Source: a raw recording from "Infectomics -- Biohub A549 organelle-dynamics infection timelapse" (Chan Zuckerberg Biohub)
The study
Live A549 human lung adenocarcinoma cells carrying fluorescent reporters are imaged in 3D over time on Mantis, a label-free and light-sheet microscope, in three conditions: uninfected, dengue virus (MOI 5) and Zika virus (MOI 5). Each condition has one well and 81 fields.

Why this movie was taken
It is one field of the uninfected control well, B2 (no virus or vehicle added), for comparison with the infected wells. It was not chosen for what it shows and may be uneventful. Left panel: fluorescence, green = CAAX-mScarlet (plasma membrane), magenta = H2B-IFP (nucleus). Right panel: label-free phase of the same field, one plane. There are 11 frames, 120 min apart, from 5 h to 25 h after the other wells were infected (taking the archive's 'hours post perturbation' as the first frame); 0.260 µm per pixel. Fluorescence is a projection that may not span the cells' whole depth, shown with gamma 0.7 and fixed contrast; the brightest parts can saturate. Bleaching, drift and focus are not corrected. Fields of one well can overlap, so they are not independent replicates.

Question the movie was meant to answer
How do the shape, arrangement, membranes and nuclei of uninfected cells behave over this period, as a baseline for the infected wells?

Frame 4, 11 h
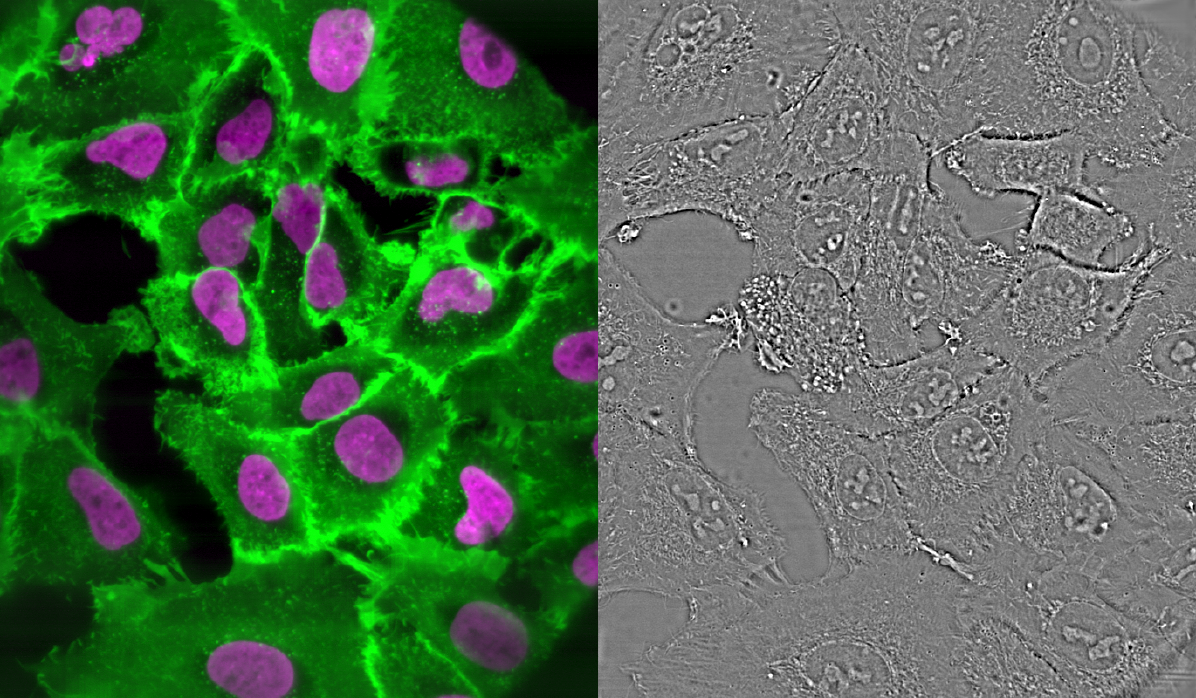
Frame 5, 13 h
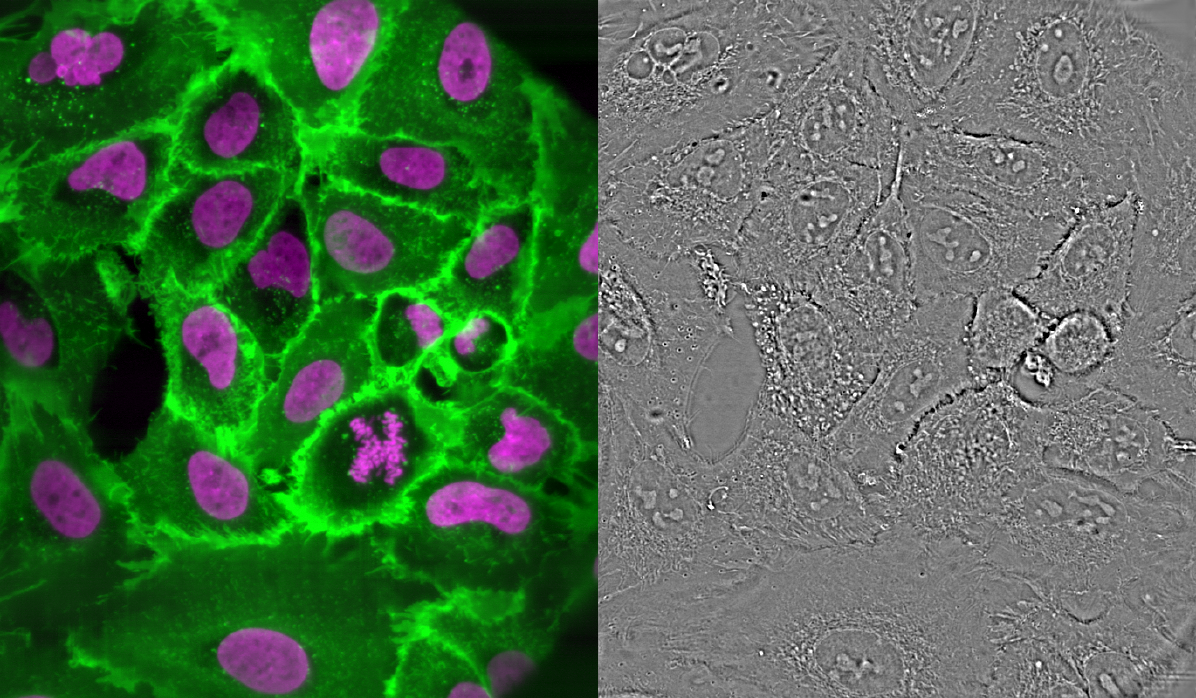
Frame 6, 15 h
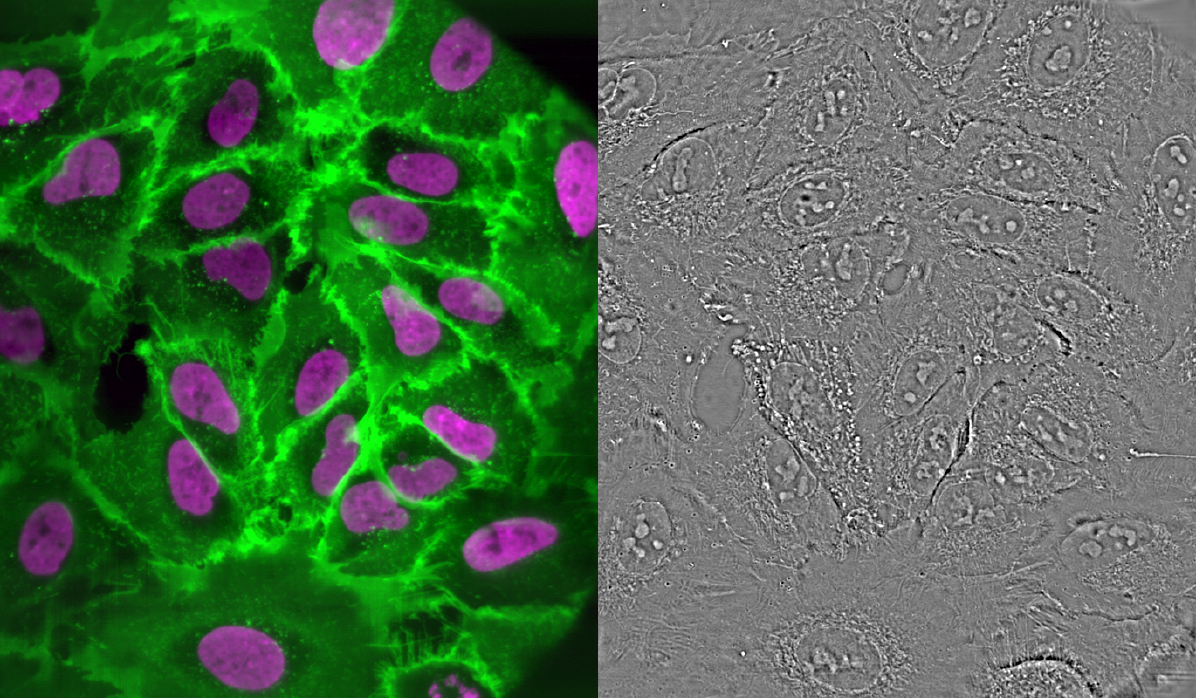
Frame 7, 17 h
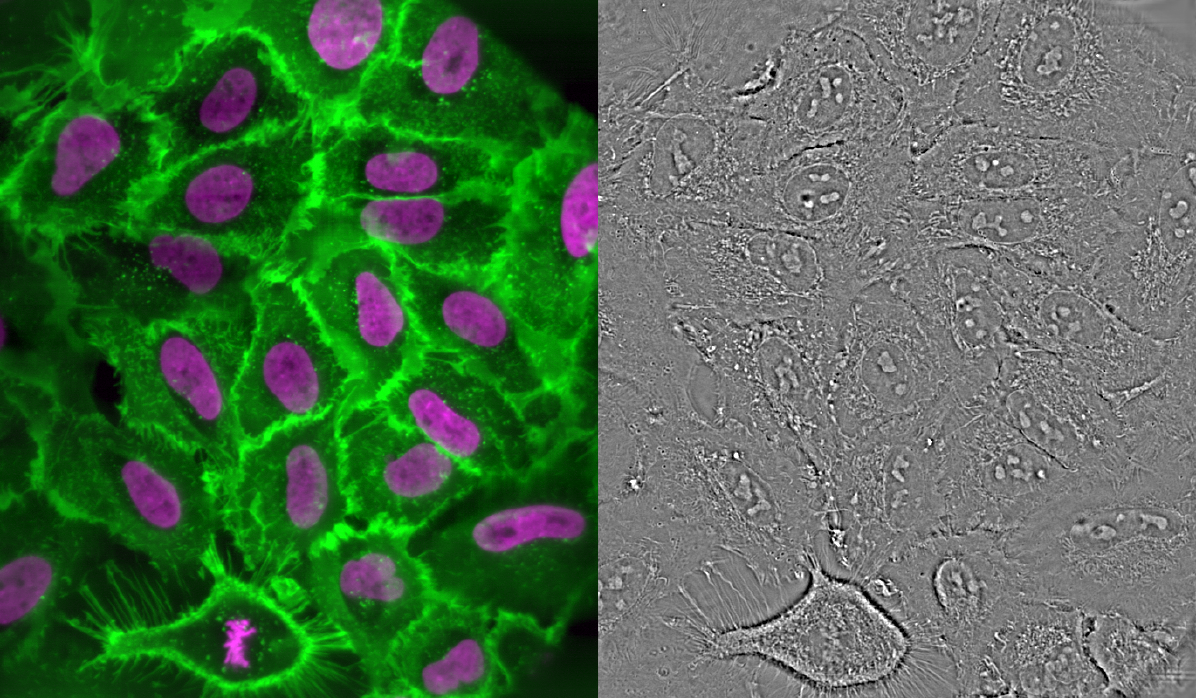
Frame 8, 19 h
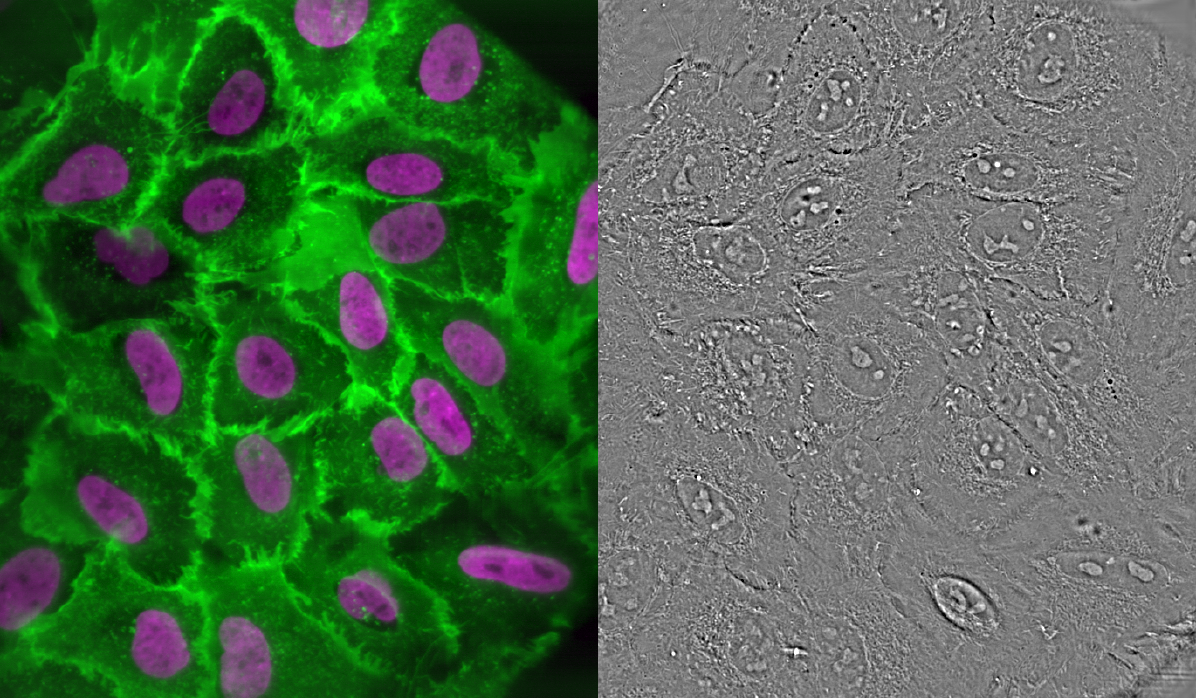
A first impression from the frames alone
Four-armed chromosome array resolves within 2 h, leaving a probable micronucleus. Seen: individually visible chromosomes form a four-armed cross at 13 h. By 15 h three flat cells with indented interphase nuclei meet there, with a small H2B body beside one and a sharp line in phase at the junction. Established: multipolar prometaphase can become bipolar before anaphase and leave lagging chromosomes. Inference: either a bipolar exit with a laggard plus an incoming neighbour, or a tripolar division. The local nuclear count favours the first. The phase line could be an intercellular bridge. This is an uninfected cell, so it matters as a baseline for virus-linked nuclear defects.

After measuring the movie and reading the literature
Cross-shaped mitosis, then a small extra nucleus
One uninfected lung-cancer cell showed its chromosomes in a four-armed cross, and two hours later three flat cells met at that spot, one with a tiny extra nucleus that stayed for ten hours; whether the cell split in two or in three cannot be settled from these images.

What cannot be tested comes first. There is no spindle or centrosome marker, no 3D stack, and no image between 13 and 15 h. How this one cell divided is therefore inference.

What is seen is one event. At 11 h an uninfected A549 cell had a plain oval nucleus. At 13 h its condensed chromosomes formed an uneven cross with two deep clefts. It covers 2.4 times the area of two side-on metaphase plates measured the same way, and saturation does not explain it. Of five well-framed prometaphase or metaphase arrays displayed, it is the only cross, and none was seen in the five other movies opened. Pull from more than two poles is the likely reason; a tilted ring flattened by projection remains possible.

At 15 h three flat cells with indented nuclei met at a membrane-rich junction within 11-16 µm of the old centre. A small round body with about 1% of the adjacent nucleus's H2B lay beside one of them. No such free body was found near the cell at 11 or 13 h, and it stays with that nucleus in six of six frames to 25 h. It is probably a micronucleus from this mitosis, though no lagging chromosome was caught.

The first reader favoured division into two plus an incoming neighbour. The evidence is split. H2B favours it: the three nuclei total 1.65-1.72 times the mother, while reference pairs reach at most 1.57 and each nucleus has an ordinary daughter's share. Projections do not conserve signal, so this is weak. Movement opposes it. The obvious neighbour is recognisable by its bright internal spot as a fourth nucleus. The remaining source, a small round cell above, would have to travel at least 151 px (39 µm) in 2 h; in 18 comparable steps of recently divided cells the maximum was 56 px. The nucleus left at its site also holds unusually much H2B for one daughter, 0.82-0.89 of the presumed mother. Yet a tripolar division requires that round cell to vanish or merge, which was not seen. I give each route about 45%. The phase line looks like an ordinary cell edge.

Errors of this general kind are background here: two of four other uninfected fields have a persistent small H2B body, and a third has a chromatin thread between nuclei. This cautions against attributing single such cells to virus; no rate or comparison with infected wells is claimed.

No paper accompanies the data. Transient multipolarity leading to lagging chromosomes and micronuclei is published, as is spontaneous tripolar division. This is one more example of a known event.

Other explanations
(a) Bipolar plus incomer, 45%. For: X1-X3 hold 0.46-0.66 of the mother's H2B, where 22 readings of single flattened daughters span 0.46-0.82 (median 0.65). The three sum to 1.65-1.72 times the mother; 11 reference pair readings, from 8 divisions, span 0.98-1.57; candidate pairs 1.05-1.25. Against: the obvious incomer, the notched nucleus at (518,442), is a fourth nucleus at 15 h by texture: bright-spot ratio 1.54, then 1.52, 1.49, 1.45 at (460,433), versus 1.15-1.28 for X1-X3. The only other source is a small round cell at (470,335). It would have to move 151, 180 or 199 px (to X3, X1 or X2); 18 steps of recently divided cells have median 39 and maximum 56 px per 2 h.
(b) Tripolar, 45%. For: that movement test; three cells at one junction in the mother's footprint; the nucleus left at the round cells' site holds 0.82-0.89 of its presumed mother, at or above the reference maximum, as if its partner had rejoined it. Against: the H2B sum, and the second round cell must vanish or merge; neither was seen.
(c) Ordinary ring seen obliquely, 12%. Against: filled centre and clefts open at the rim. Not excluded without 3D.
(d) Distorted early anaphase, 5-8%: the array can be read as an H. No furrow is seen.
(e) Small body is debris, a bleb, or from the neighbouring division, 20%.
(f) Saturation, splice or display scaling: not supported (neighbours continuous).
(g) Projection: could flatten a 3D array into a cross, and could superpose cells to give a false three-way meeting in one frame; it cannot easily explain a body that follows one nucleus for six frames. Averaging is not involved.

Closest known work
Nearest, PMC6687892 (opened, passages): live RPE1 H2B/EB3 cells; transient multipolar spindles cluster to bipolar before anaphase, lagging DNA is more frequent (31% vs 5%) and 80-90% of lagging DNA ends in micronuclei. Same proposed sequence. Differs: aphidicolin, RPE1, spindle marker, many cells.
PMC2719800 (opened, passages): unstable colorectal cancer lines often form multipolar prometaphases, nearly all divide in two, with lagging chromosomes. Differs: other lines, fixed spindle and kinetochore stains plus live phase contrast.
PMC13325660 (opened, passages): spontaneous tripolar mitosis at about 1-2% in MCF10A with surviving daughters. Same as rival (b). Differs: line, scale.
PMC7502055 (abstract only): etoposide-induced micronuclei in HeLa-H2B-GFP mostly persist.
PMC5303270 (abstract only): Zika virus and supernumerary centriolar foci; not tested here.
Left as new: only that one uninfected A549 cell in this dataset shows it.

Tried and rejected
Notched nucleus as the third cell: rejected by texture. Nuclei to the left at (313,390) and (217,485) as incomers: each has its own successor at 15 h. H2B totals as a decisive test: no, because the gamma-encoded projection does not conserve signal (normal pairs often exceed the mother). Reference division A (0.75-0.83) was left out of the ranges because its mother is in the brighter first frame, and pairs still rounded (0.70-1.06) were left out as not comparable. Phase texture to date nuclei after division: ambiguous. Automatic micronucleus counts: dominated by debris, out-of-focus specks and edges. The 13 h micronucleus box in a check fell on chromosomes and was replaced by a check.

